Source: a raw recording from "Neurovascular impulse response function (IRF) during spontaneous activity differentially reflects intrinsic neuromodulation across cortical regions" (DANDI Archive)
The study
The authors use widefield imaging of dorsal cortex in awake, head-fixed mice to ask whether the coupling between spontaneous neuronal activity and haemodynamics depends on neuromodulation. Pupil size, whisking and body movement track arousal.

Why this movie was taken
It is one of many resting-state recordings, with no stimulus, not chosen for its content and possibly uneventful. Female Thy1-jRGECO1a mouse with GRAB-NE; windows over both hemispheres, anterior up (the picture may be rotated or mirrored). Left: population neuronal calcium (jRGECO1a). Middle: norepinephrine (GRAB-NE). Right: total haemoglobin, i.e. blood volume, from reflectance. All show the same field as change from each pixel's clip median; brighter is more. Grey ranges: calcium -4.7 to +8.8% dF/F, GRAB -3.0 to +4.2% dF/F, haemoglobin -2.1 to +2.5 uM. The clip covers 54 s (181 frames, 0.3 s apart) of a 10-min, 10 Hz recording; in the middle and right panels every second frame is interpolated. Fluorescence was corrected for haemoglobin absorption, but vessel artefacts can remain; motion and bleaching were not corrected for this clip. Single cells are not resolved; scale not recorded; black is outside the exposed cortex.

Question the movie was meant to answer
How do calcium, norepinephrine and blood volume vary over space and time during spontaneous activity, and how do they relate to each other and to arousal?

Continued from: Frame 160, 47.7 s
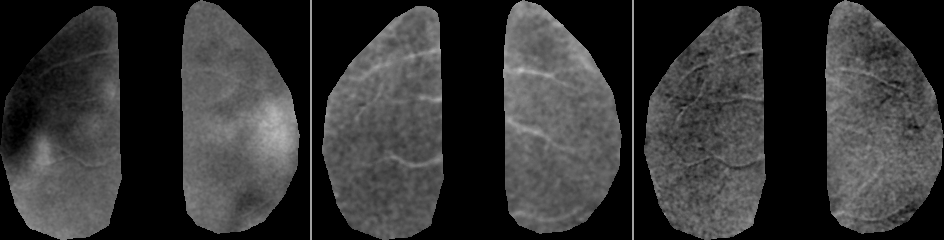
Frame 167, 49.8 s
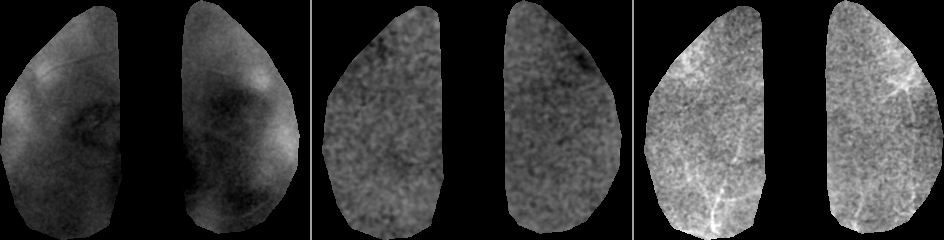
Paired anterolateral neurons fire again, and this time a vascular response to them stands out clearly. The near-mirror calcium foci appear by 48.0 s, stay compact and bright through 48.6 s, then fade, while adjacent lateral cortex falls silent, most deeply at 49.2 s in one hemisphere and 49.5 s in the other. Sustained focal firing beside local down states would fit.

Blood volume rises at both foci from about 48.6 s, and by 49.2-49.5 s a star of branching vessels brightens over one, probably arterioles dilating. The lag, roughly 0.6-1.2 s given interpolation, matches the 39-40 s episode. The rise begins while GRAB-NE is only slightly above median and blood volume elsewhere is still low, so it is local rather than part of a general refill.

GRAB-NE then falls below median as blood volume refills broadly and posterior branches brighten, consistent with constriction easing. Its darkest spots overlie the dilated sites, implicating absorption residue. Both lateral fields fire by 49.8 s as medial cortex is suppressed, too late to cause this refill.

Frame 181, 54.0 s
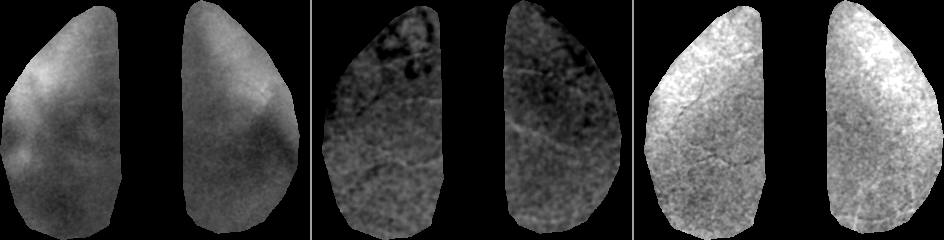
Excitatory activity passes from lateral cortex to a broad frontal and anterolateral burst, and blood volume follows each step. The lateral fields fire in turn and then together: both rise at 50.4 s, one peaks near 7% at 50.7 s, the other at 51.0 s, and both burst at 51.6 s with frontal patches, among the strongest lateral firing of the clip. As they fall silent, calcium forms a weak oblique band from lateral to medial cortex around 51.9-52.2 s, with a counterpart opposite. Lateral troughs by 52.5 s resemble paired local down states. Frontal and anterolateral neurons then fire on both sides from about 53.1 s and remain active at 54.0 s, consistent with shared motor-network drive. Yet whisking and body movement stay at or below their medians and the pupil is at its smallest, so this is activity of a quiet animal.

Blood volume rises over both lateral fields by 51.3-52.2 s, about 0.6-1.2 s after these bursts, and in one hemisphere stays high at 52.5 s when neurons there are suppressed, so dilation outlasts firing. By 54.0 s it is highest frontally and anterolaterally; local drive probably adds to a wider rise that was already under way.

GRAB-NE falls broadly after 51.6 s to its lowest level of the clip, about -1.8% by 52.8-53.4 s. Easing noradrenergic constriction at low arousal could assist filling, but the black frontal vessel loops return, so absorption residue or motion probably exaggerates the drop.

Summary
Excitatory neurons in dorsal cortex fired in short, recurring, mostly bilateral patterns, while vessels combined local responses with cortex-wide swings. Medial sensorimotor cortex, often an arc around a quieter core, was active at 0-2.5, 18-21.3, 28.8-29.7 and 35.7 s, and posterior cortex at 13.2 s. Lateral fields fired at 3.9, 5.7-8.1, 21.9, 26-28.2, 33-34.8, 36.9, 44.7 and 50.4-51.6 s; compact anterolateral pairs flared near 10, 23, 25, 39 and 48 s. Shared callosal or thalamic input probably links the sides, though the lateral fields often took turns (34.5-34.8, 47.7 s). Widespread calcium troughs often followed bursts.

Blood volume rose near some active sites about 0.6-1.5 s later, probably through arteriolar dilation, and outlasted firing. The response was clear after anterolateral flares and several medial bursts, but small on average after brief lateral bursts. Other rises and falls were too broad or too early to be responses to the nearest burst. GRAB-NE changed mostly uniformly, as diffuse locus coeruleus release would produce, and often opposite to blood volume: up as vessels emptied (18.0, 30.6 s), down as they refilled (33.0, 54.0 s). Noradrenergic constriction and its release fit that pattern but were not tested.

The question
The movie answers partly. Calcium was regional and fast, norepinephrine nearly global and slower, and blood volume a mixture. Local neural coupling shows best at 20-21.6, 30.0, 39.0-40.2 and 48.0-49.8 s. Across the clip GRAB-NE and blood volume were only moderately opposed (correlation about -0.4, strongest with GRAB-NE leading by 0 to 0.6 s), mainly frontally and hardly at all posteriorly. Exceptions matter: both were above median at 13.2 s, and medial blood volume was high during the 1.8 s GRAB-NE surge.

Behaviour was recorded as 2-s averages. Medial calcium followed body movement closely (correlation about 0.8, and still about 0.65 without the two largest bursts); peak lateral firing did not follow movement or whisking. The largest GRAB-NE rises, at 1.8 and 20.4-22.2 s, came with strong movement and medial firing, but a smaller movement at 28-30 s brought none. GRAB-NE also tended to be lower as the pupil shrank from about 41% to 31% late in the clip, so arousal and norepinephrine broadly agree.

A control mouse with a norepinephrine-insensitive sensor still showed global swings of -1.6 to +2.1%, the same vessel lines and a similar frontal opposition to blood volume. Only the 1.8 and 20.4-22.2 s rises and the 52.8-53.4 s low exceed that range, so smaller GRAB-NE changes and the frontal opposition may be residue.

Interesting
First, medial and lateral networks often alternated within about a second (28.2-28.8, 34.8-36.9 s), and the alternation matches behaviour: medial cortex fires when the body moves, lateral cortex bursts mostly when it is still and whisking is low. Quiet wakefulness, when callosal coupling of barrel cortices is strongest in other work (PMC8253780), may release the lateral pattern. I am fairly sure of the movement link, from one clip; lateral and core activity together at 40.8 s shows the alternation is not strict. Faster movement traces and silencing one network would separate causes.

Second, lateral calcium often fell far below median after bursts, sometimes on one side only (47.7, 49.2 s). Local down states could explain this; so could withdrawn thalamic drive. My confidence in the troughs is high, in down states low. Laminar recordings in cortex with simultaneous thalamic recording would test it.

Third, around 20 s blood volume was held near or slightly above median over active medial cortex, then rose, while frontal and posterior surround fell. Local dilation may override diffuse constriction, effectively steering blood toward active tissue, as proposed elsewhere (PMC10923894); flow diversion is an alternative. Confidence is moderate, from one clear episode. Two-photon arteriole diameter measurements during locus coeruleus stimulation, with and without adrenergic blockade, would help.

